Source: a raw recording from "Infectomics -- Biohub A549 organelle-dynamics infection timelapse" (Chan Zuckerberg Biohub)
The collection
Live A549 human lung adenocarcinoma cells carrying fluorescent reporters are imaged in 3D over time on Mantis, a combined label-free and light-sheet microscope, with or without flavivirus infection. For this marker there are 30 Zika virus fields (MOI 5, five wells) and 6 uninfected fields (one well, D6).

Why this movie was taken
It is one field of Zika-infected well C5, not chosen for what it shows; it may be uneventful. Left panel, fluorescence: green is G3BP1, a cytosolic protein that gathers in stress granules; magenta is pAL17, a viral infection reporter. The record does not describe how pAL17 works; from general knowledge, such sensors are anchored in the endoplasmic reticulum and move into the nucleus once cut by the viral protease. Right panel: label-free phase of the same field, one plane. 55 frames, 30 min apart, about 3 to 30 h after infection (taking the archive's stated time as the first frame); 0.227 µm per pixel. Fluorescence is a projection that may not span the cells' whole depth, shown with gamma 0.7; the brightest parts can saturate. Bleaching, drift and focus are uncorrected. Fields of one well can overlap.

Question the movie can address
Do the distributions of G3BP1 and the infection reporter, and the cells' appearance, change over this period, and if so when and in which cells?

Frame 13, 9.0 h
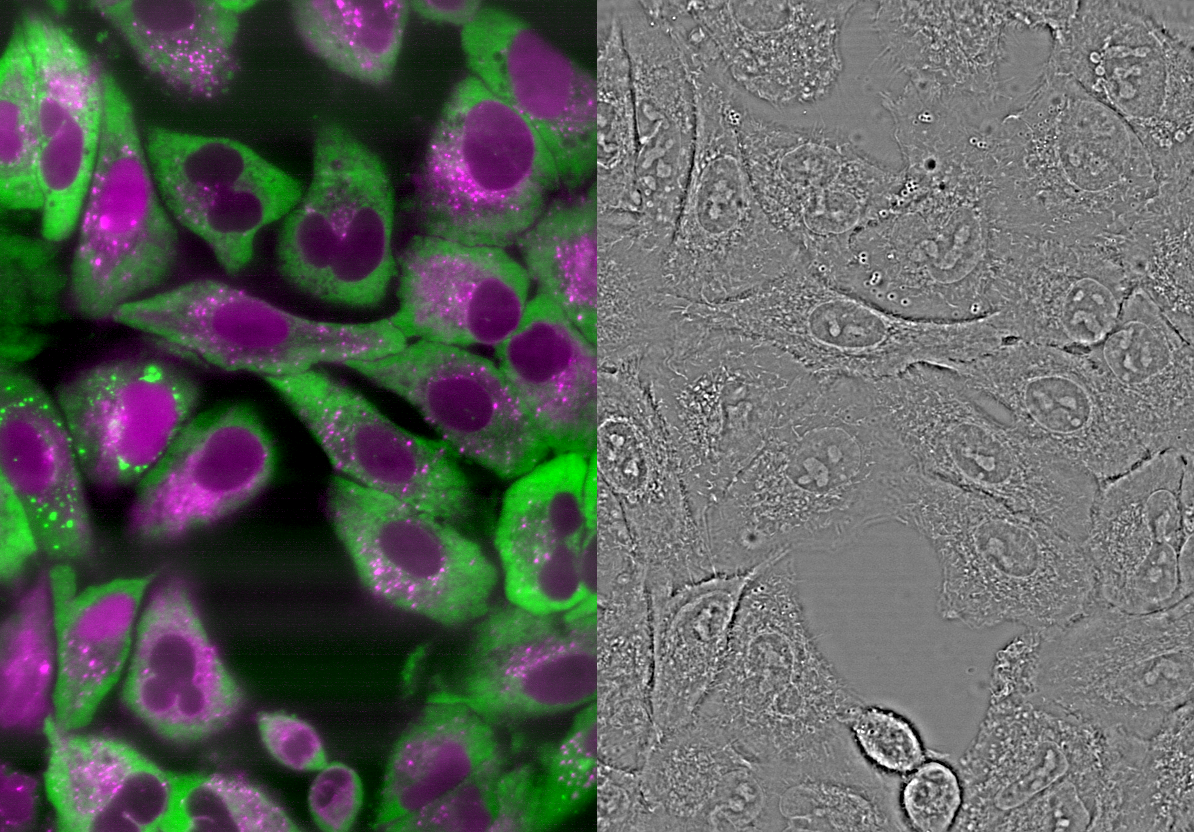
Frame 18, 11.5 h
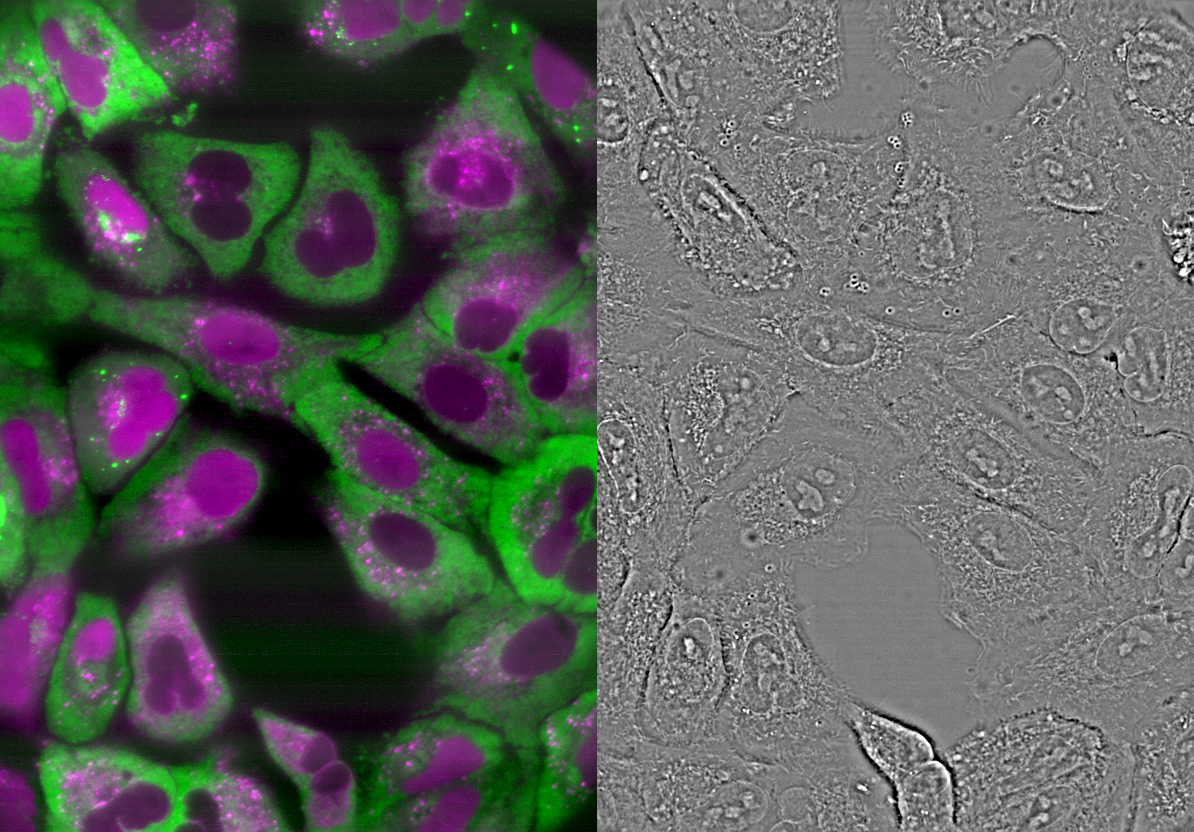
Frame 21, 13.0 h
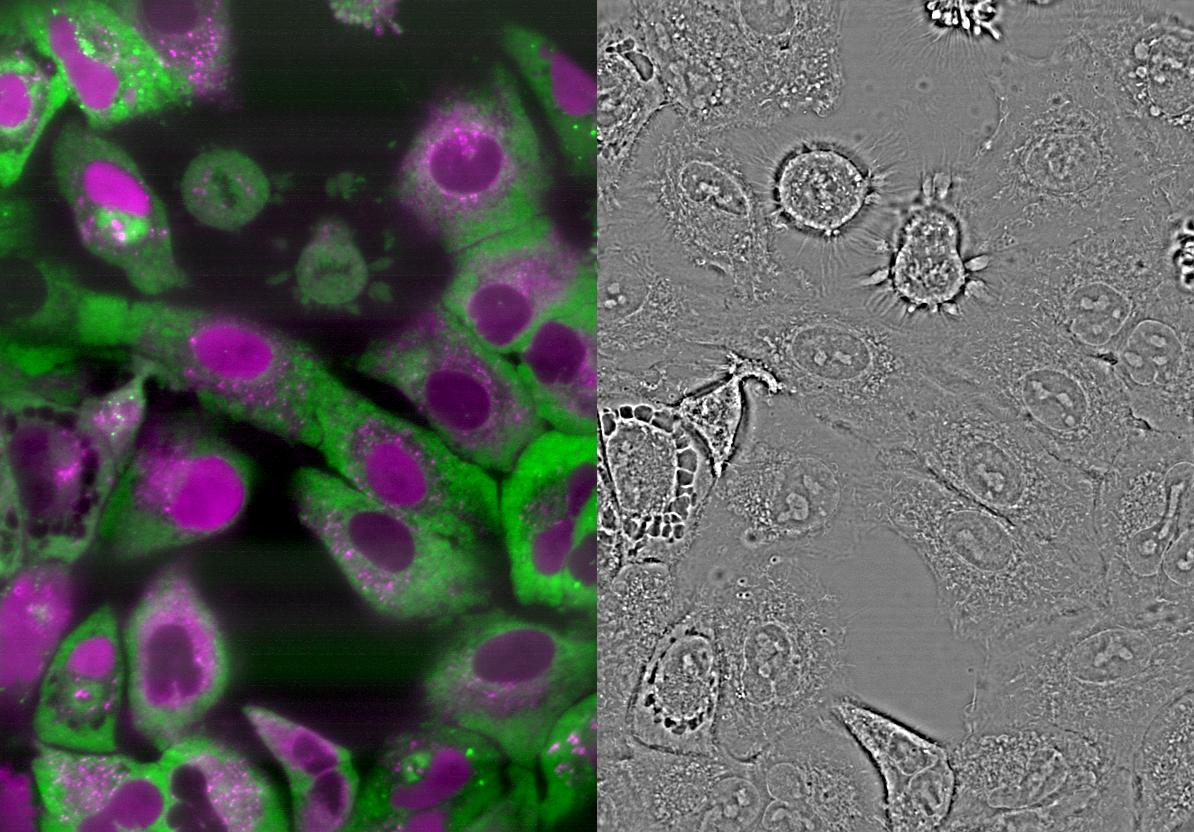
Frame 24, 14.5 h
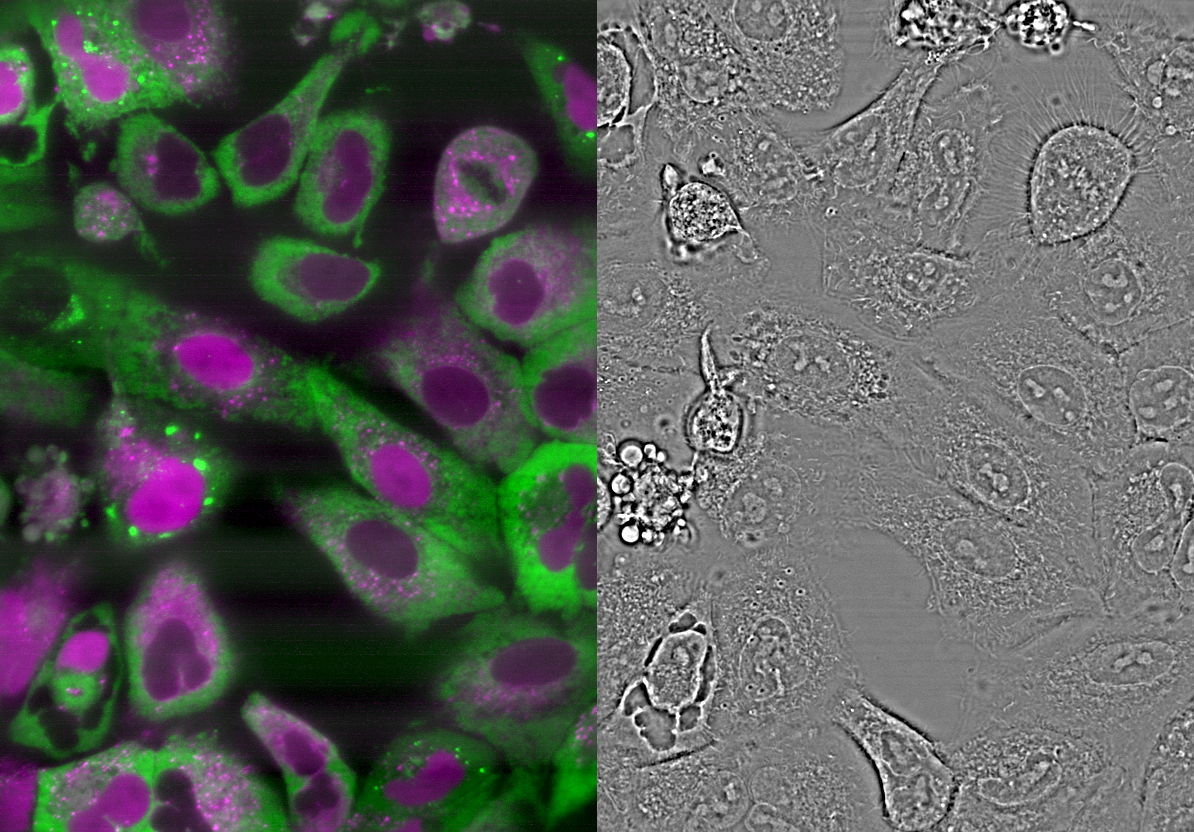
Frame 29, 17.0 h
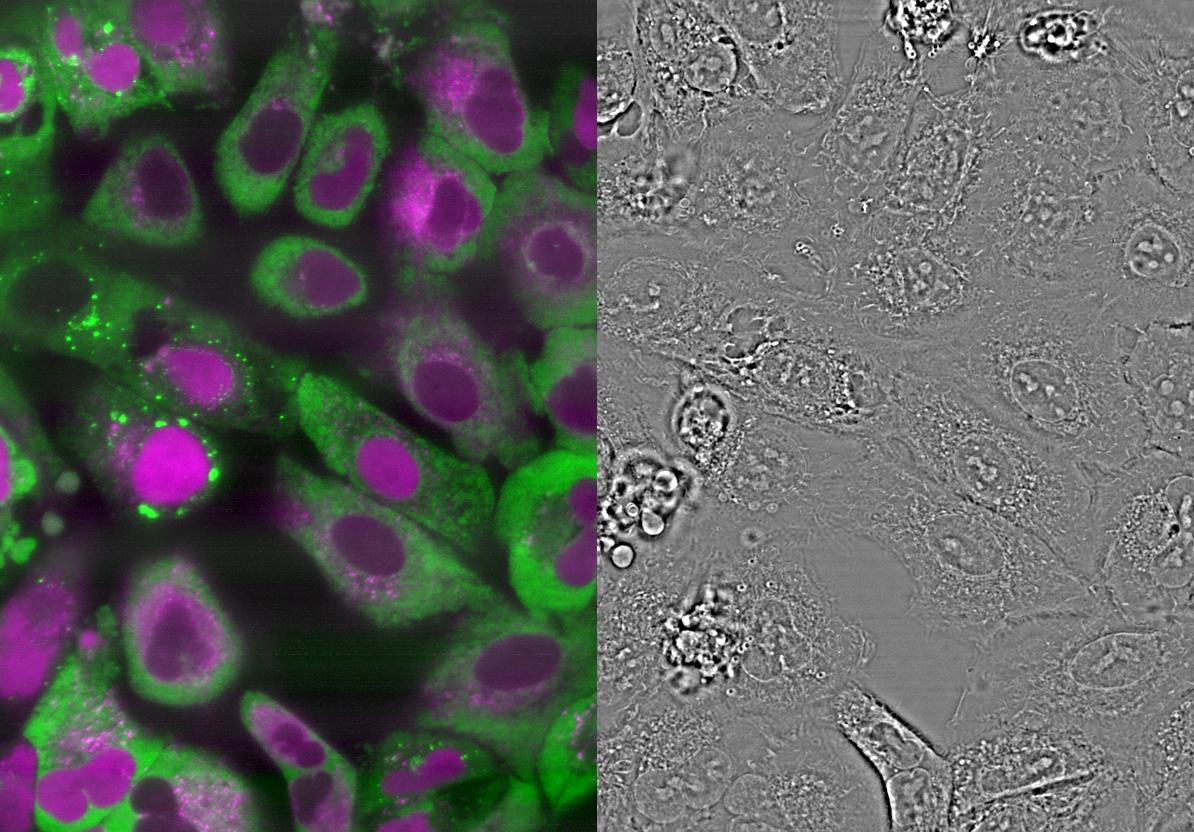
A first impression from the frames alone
G3BP1 condensation appears to travel cell to cell across the left and central part of the field. Seen: onset is roughly ordered by neighbourhood. The left-edge cell and the pair's left member condense at 8.5 h, the upper-left cell at 11.0 h, the pair's right member and the pAL17-poor left-side cell at 14.0 h. The cell left of centre follows at about 16-16.5 h, the elongated cell right of centre at 17.5 h, the small cell above centre at 18.5 h, and its vacuolated sister by about 20.5 h. Several right-side cells never condense. The notes call the field asynchronous but do not test spatial order. Inference: a local signal such as interferon priming of PKR, material from dying neighbours, junctional coupling or locally shared virus dose could advance onset in neighbours. Counter-evidence: isolated foci at the right edge at 7 h, the top edge at 9.5-10 h and lower right by 13 h, and few cells overall.

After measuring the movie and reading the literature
No sign stress granules spread cell to cell
In Zika-infected lung cells, stress-granule-like spots appear at different times in different cells; in 50 such cells we found no sign that they pass between neighbours, and they were likelier in cells whose own infection signal had already risen.

The tests against travel came out null, but cannot exclude a weak effect; the cause of the timing could not be tested, since nothing here was perturbed.

The first reader saw G3BP1 foci start at the left edge and apparently pass from cell to cell. The onset times are right in 9 of 9 named cells, within 30 min, by a detector that ignores nuclear edges. The uninfected field never shows comparable clusters in 55 frames; the four other Zika fields do.

The travel is not supported. In the 9 named cells distance from the first two correlates with onset (rho 0.87), but the field holds 15 condensing cells, and over all 15 rho is -0.03. No origin or axis orders them. Choosing the best 9 of 15 shuffled onsets does as well in 93% of trials.

In four fields, 93 tracked cells include 50 that condensed. Having a neighbour that condensed in the previous 6 h did not detectably raise a cell's hazard: odds ratio 0.93, 1.41 and 1.12 at 25, 32 and 41 µm, none significant. Near pairs are no more synchronous than chance (p 0.83, 0.24, 0.52). Simulated waves are found always when clean, in 60-75% of runs when noise equals signal and 30-60% when noisier.

What does matter is whether the cell's own nuclear pAL17 had risen: 37 onsets in 566 cell-frames after the rise against 13 in 1,609 otherwise, odds ratio 6.6 with field and time held fixed. The exact timing is less clear. A pooled rho of 0.68 shrank to a borderline result when tracking windows were respected (p 0.06); 8 of 45 cells condensed first, 5 of 50 without any rise, and 17 of 62 reporter-positive cells did not condense while tracked. So infection state is associated with condensation; that it sets the clock is inferred.

Processing: fluorescence is a projection, gamma-coded and fading. A partial projection could hide foci and so miss or delay some onsets, and overlapping cells could blur assignment; drift in focus could add noise that weakens a spatial signal. None of these makes an uninfected field show clusters. The reader's apparent order came from excerpting cells, as the best-subset control shows. Fields were hand-tracked and cell lists are incomplete.

Nearest opened paper: paracrine G3BP1 granules after calicivirus infection. What is left beyond it is a negative spatial test in Zika. The dataset has no paper. A side lead, one-to-two-frame bursts in D5 field 0000, needs its own test.

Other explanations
Travelling local signal (PKR priming, junctions, dying neighbours): about 5% as dominant cause, about 20% as a weak contributor. For: the reader's 9 cells; two nearby cells starting together at 8.5 h; a non-significant odds ratio of 1.41 at 140 px. Against: every spatial test is null, early foci occur on all sides, and the best-subset control fails. A small effect is not excluded: only 4 onsets were exposed at 110 px and power is low for noisy waves.
Locally shared virus dose: about 10%. Against: reporter timing is not spatially clustered (rho -0.08, 249 pairs).
Sister similarity: not testable. Two apparent sister pairs are 3 and 2 frames apart, but M1 (f49) and M2 (not condensing) are discordant, and p and q in B5 show only one-frame bursts.
Shared stress downstream of infection or cell death, with reporter and foci both effects: not separable here.
Artefact: unlikely for the foci (see full report).

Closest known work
Nearest: PMC8976915 (opened, passages read): virus-free supernatant of calicivirus-infected cells induces G3BP1 'paracrine granules' in bystanders, with faster disassembly than arsenite granules. Same: local induction idea. Different: calicivirus; no neighbour-order test in the passages read.
PMC6613768 (opened, passages read): about 10% of fixed Zika-infected cells contain TIA-1 granules. Same: a minority show granules. Different: no time-lapse or spatial order in the passages read.
PMC9640912 (opened, passages read): FlavER, an ER-anchored protease-cleaved nuclear reporter in dengue-infected U2OS, translocating from about 8 h. Probably the same kind of sensor as pAL17; no G3BP1.
PMC3509664 (opened, passages read): review whose reference list includes Ruggieri 2012 on oscillating stress granules; that original was not opened.
PMC11308913 (abstract only): method for collective signalling waves.
Left as new: only a negative spatial test; no new phenomenon.

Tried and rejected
Difference-of-Gaussians spots: rejected, nuclear edges gave false spots. Automated nuclear segmentation: failed on gaps and lobed nuclei, so cells were tracked by hand at key frames; edge onsets X and Z were set by eye. Single-origin wave and x/y gradients: null. Neighbour exposure by permutation: null at three radii, with and without non-condensing cells (20 against 17.3 expected at 140 px, p 0.24). Reporter time as a strong clock: withdrawn after the window-respecting permutation (p 0.06). The unadjusted table (45 of 62 against 5 of 31) is replaced by the hazard test. Limits: incomplete cell lists at edges and in dense areas; crude nuclear/cytoplasmic ratio with one threshold; tracking not blinded to onset.

